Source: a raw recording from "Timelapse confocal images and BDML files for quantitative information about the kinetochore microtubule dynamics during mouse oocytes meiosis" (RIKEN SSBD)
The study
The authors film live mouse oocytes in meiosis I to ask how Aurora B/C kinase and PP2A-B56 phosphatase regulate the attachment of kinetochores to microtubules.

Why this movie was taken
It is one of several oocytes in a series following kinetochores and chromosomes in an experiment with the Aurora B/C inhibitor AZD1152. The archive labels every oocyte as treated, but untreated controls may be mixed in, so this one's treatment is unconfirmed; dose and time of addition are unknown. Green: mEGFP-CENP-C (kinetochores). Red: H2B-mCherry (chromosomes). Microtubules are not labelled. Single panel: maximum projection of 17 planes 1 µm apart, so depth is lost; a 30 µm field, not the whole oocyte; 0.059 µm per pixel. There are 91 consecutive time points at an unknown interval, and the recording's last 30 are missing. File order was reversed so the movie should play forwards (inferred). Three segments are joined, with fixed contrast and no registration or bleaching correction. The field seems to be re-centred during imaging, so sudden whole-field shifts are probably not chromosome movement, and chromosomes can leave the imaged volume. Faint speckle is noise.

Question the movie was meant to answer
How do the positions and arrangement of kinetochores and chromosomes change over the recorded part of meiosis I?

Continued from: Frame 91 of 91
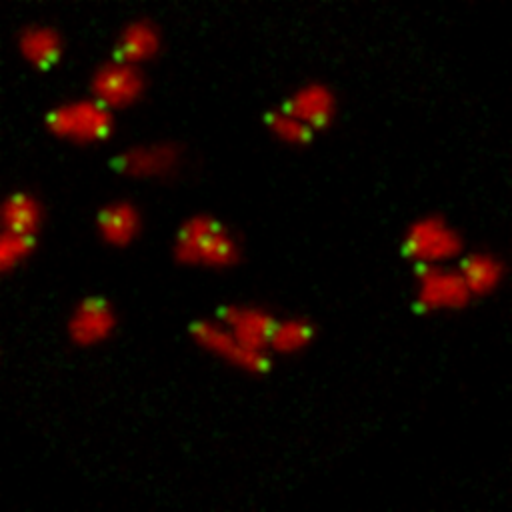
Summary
In meiosis I, chromosomes condense into bivalents (crossover-linked homologs), and microtubules then orient each bivalent's two kinetochores toward opposite poles. Here the chromatin begins as a shell around the nucleolus (frame 1). The shell collapses by frame 7, and condensed bodies separate by frame 13. By frame 17 bivalents surround an open centre, mostly with kinetochores inward and arms outward, probably because unseen microtubules push on the arms. Clusters then come apart stepwise: nearly 40 CENP-C spots already resolve by frames 31-34, and separate bodies fit 20 bivalents by frames 62-65. Tension-like stretch appears on only a few. The oval bivalent stretches and relaxes repeatedly from frame 54. The bent one reaches 3.8 µm between kinetochores by frame 62 and later stays near 4.5-5 µm. From frame 65, some bivalents cross the ring's interior, including one that travels about 12 µm by frame 89. The record ends in prometaphase, without a plate or homolog separation. The frame interval is unknown, so rates cannot be given.

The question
The movie answers this partly. It clearly shows chromatin going from a perinucleolar shell (frame 1) to clustered, condensed bodies (frame 13), then a ring with kinetochores mostly inward (frames 17-44), and finally a looser group that exchanges neighbours and crosses the centre (frames 65-91). Kinetochore arrangement shifts only in some bivalents: several near the bent one, joined by the oval, gain roughly parallel axes (frames 62-82), suggesting local bi-orientation, while many keep same-side pairs at frame 91. Depth is lost, so a ring seen down a spindle axis could hide pairs oriented along that depth. Alignment and anaphase are not recorded. Without labelled microtubules, attachment type is inferred. Two other oocytes of the series, their treatment equally unconfirmed, form parallel, stretched arrays roughly 55-65 and 83 frames after shell collapse; this record stops about 84 frames after. If the interval is shared, it lags the first but ends about when the second aligned. Neither slow alignment nor unstable stretch can therefore be assigned to AZD1152.

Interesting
1. The bent, slender bivalent becomes the most lastingly stretched (frames 62-91), while compact ones keep close pairs. A distal crossover may let its homologs extend under little force. The difference is clear; the cause is a guess. Test: map crossovers with MLH1 on chromosome-identified bivalents, and sever kinetochore fibres by laser to see whether spacing recoils.

2. A long bivalent folds, reopens turned about 85° (frames 81-82), then crosses the ring with one kinetochore leading (to frame 89). It may have detached and re-attached to one pole. Transport is well supported; attachment change is tentative, since tilt could contribute. Test: image microtubules and kinetochores in 3D, with and without CENP-E or dynein inhibition.

3. Neighbouring bivalents part late and meet again (four-spot body, frames 44-73; a new one at frame 91). Centromere links could explain early clusters, crowding the later contacts. Confidence is low because depth is lost. Test: use 3D stacks and pericentromeric satellite labelling to look for physical bridges.

